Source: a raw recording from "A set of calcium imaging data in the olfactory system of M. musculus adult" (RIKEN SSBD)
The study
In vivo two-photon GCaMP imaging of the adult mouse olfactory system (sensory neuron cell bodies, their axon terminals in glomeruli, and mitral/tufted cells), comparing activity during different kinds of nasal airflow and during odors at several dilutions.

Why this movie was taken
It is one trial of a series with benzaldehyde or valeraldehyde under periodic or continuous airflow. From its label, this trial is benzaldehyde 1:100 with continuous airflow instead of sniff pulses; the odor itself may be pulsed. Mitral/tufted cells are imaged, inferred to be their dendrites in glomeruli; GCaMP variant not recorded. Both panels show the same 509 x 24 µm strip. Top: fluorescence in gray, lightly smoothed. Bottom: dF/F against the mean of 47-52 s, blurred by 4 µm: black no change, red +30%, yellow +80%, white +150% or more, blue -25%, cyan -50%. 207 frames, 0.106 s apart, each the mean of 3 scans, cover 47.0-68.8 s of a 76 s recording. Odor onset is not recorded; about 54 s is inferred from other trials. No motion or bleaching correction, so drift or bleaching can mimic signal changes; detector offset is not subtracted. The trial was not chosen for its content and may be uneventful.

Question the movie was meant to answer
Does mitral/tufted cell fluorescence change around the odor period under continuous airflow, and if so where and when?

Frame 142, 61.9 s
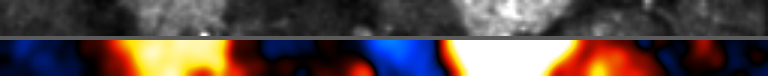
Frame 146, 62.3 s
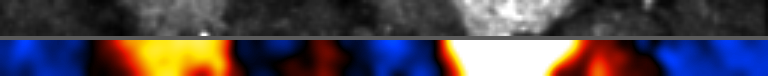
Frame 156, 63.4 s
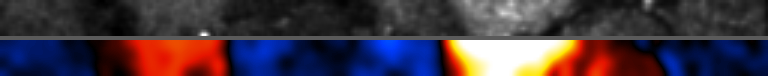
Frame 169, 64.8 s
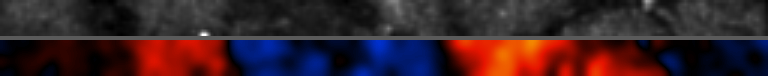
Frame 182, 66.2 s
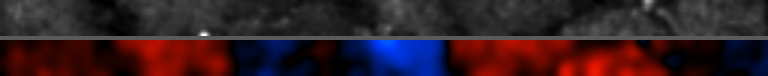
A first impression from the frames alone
One glomerulus free-runs near 0.5 s after being paced at 0.6 s, holding its period while amplitude collapses. SEEN: after the shared beat stops, crests fall near 61.8, 62.3, 62.8, 63.3, 63.85, 64.5, 64.95, 65.5, 66.0 and 66.45 s (times from my notes). The spacing is about 0.45-0.65 s with no clear lengthening, while the signal falls from display saturation to about +20%. No neighbour shares these crests. The pre-odor burst at 51.5 s also had a second crest 0.4 s later. KNOWN: external tufted cells burst intrinsically and can synchronise a glomerulus in slices. INFERENCE: tufts here may form a local oscillator with its own period, entrained to 0.6 s by the odor pulses and then released. A period that survives amplitude loss would suggest fewer cells joining each burst rather than a slowing pacemaker. The final crests are close to noise.

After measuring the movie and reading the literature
One glomerulus keeps pulsing after the odor stops
In two of two benzaldehyde recordings from what appears to be the same strip, one cluster of olfactory bulb dendrites keeps flashing for a few seconds after the odor-driven beat ends, about every 0.5 seconds instead of every 0.6, but the flashing is clearly regular in only one of the two.

What could not be tested comes first: no sensory terminals, breathing trace, valve trace or second drive period exist here, so the origin of the rhythm is open. The test for a true clock favours one in 1 of 2 trials and is undecided in the other.

When the benzaldehyde pulses end, most of the strip loses its beat within a second, but one glomerulus keeps pulsing. It had beaten at 0.59-0.61 s with its neighbours; after its last driven crest at 61.8 s it made nine more by 66.5 s, fitted period 0.53 s, no trend in spacing. The first reader's times are right to about 0.05 s.

In this movie the rhythm is real. Its autocorrelation (0.68 at 0.53 s) is unchanged by filter width and reached by 0 of 124 other windows from four continuous-airflow movies and by 0 of 2000 runs of each noise type. Spectral concentration alone is borderline (p=0.05). Eight of eight tiles of the glomerulus rise together. Clipping affects only the earliest crests.

It is not leftover stimulus: crests slide against a 0.6 s clock, and airflow-sensitive glomeruli, which swing 0.2-0.3 log units under periodic flow, show 0.01-0.03 near 1.9 Hz after this odor against 0.10 here.

In the only other benzaldehyde trial the same switch occurs (0.50, 0.50, 0.48 s), but the series then has gaps of 1.05 and 1.09 s. Random bursting with a 0.4 s refractory time matches that trial in 37% of runs and movie 33 in 0.6%. The trials align early, but not significantly after 2.2 s. In 0 of 4 valeraldehyde trials is there a train, though drive was weak there.

I read this as a local burst afterdischarge: strong drive leaves one glomerulus excited for seconds (mean level decays over about 1.4 s, isolated transients end in about 0.6 s), and it bursts with a minimum gap near half a second. Whether a pacemaker or refractoriness sets the gap is undecided. At rest its bursts are 0.3-2.7 s apart, so 0.5 s is not a resting period. Amplitude does not simply collapse; the fractional rise dips near 64 s and recovers. Cell type, entrainment and recruitment are untested.

The nearest paper I opened, PMC6597857, reports mitral responses outlasting sensory input for seconds; left as new is the half-second rhythm in one glomerulus. Bursting, entrainable tufted cells and mitral long-lasting depolarizations are known from slices (cited). The likely source paper and key slice papers could not be opened.

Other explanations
Probabilities of the descriptions overlap.
1. Refractory random bursting rather than a clock (about 0.4). With decaying drive, 0.4 s and 0.45 s refractory times give movie 33's regularity in 0.6% and 1.2% of runs, but movie 34's in 37% and 74%. A clock with 0.03-0.06 s jitter fits movie 33 (37% and 5%); movie 34 needs 0.06-0.15 s. No single jitter fits both well.
2. Tonic lingering odor or prolonged sensory input supplying the drive (about 0.3, compatible with the best explanation); not testable here.
3. Rhythmic sensory neurons (about 0.1): oscillating receptor neurons are cited in PMC13116878; they would have to synchronise. Terminals not imaged.
4. Breathing or central respiratory drive near 2 Hz (about 0.08): no trace. It would have to reach E alone. Weak late alignment leaves it open.
5. Residual 0.6 s odor pulses (about 0.03): crests slide steadily against a 0.6 s clock.
6. Airflow ripple (about 0.03): absent from A, D, G.
7. Noise, filtering or look-elsewhere (about 0.02 for movie 33; for movie 34 the train after its first three beats could largely be irregular bursting).
8. Motion or heartbeat alias (about 0.01): averaging 3 scans at 28 Hz leaves a 7-8 or 11 Hz signal able to alias near 2 Hz, but it would modulate neighbours and the resting period too.

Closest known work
Nearest opened: PMC6597857 (passages read), artificial inhalation with two-photon imaging in anesthetized mice: mitral excitation outlasts sensory input, often longer than 4 s, source unclear, intrinsic properties or external tufted cells suggested. Same: mitral/tufted activity outlasting input. Left as new: a roughly 0.5 s rhythm within the outlasting activity, in one glomerulus; not seen in the passages read.
PMC6620393 (passages read), slice: external tufted spontaneous bursts, suggested tufted-mitral reverberation, cites mitral long-lasting depolarizations (Carlson 2000). Differs: slice, single cells.
PMC13116878 (passages read): glomerulus as functional unit; cites Hayar 2004 on external tufted cells that burst at theta frequency and are entrained by patterned input.
PMC7615692 (passages read): persistent independent columnar oscillators, but gamma/beta range.
PMC7378796 (passages read): sniff-locking. PMC8275716: M/T calcium versus electrophysiology; no post-odor rhythm in the passages read. PMC12637039: abstract only.
Not open: PMC6772924 (Carlson 2000), PMC6729710 (Hayar 2004), PMC6671542 (Liu & Shipley 2008), PMC3424091 (Shao 2012).
From memory, untested: Schoppa & Westbrook 2001, about 2 Hz glomerulus-specific mitral oscillations after stimulation in slices; possibly the nearest match.

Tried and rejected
Noise and filter artefact (surrogates through the same filter, five filter widths, 124 comparison windows). Motion. Airflow leakage. Residual 0.6 s pulses. Display clipping: up to 4-6% of E pixels at the first two or three crests, 0% in every frame sampled from 63.0 s in movie 33 and from 61.6 s in movie 34, so it can only flatten the earliest crests. No duplicate frames. Processing: averaging 3 scans to 0.106 s gives about 5 samples per beat, enough to time but coarse; the excerpt ends at 68.8 s, after the train. Narrowed: a permanent pacemaker (resting events irregular), smooth amplitude collapse, and a clock in both trials. B and F show one small shoulder near 62.0 s, no train.

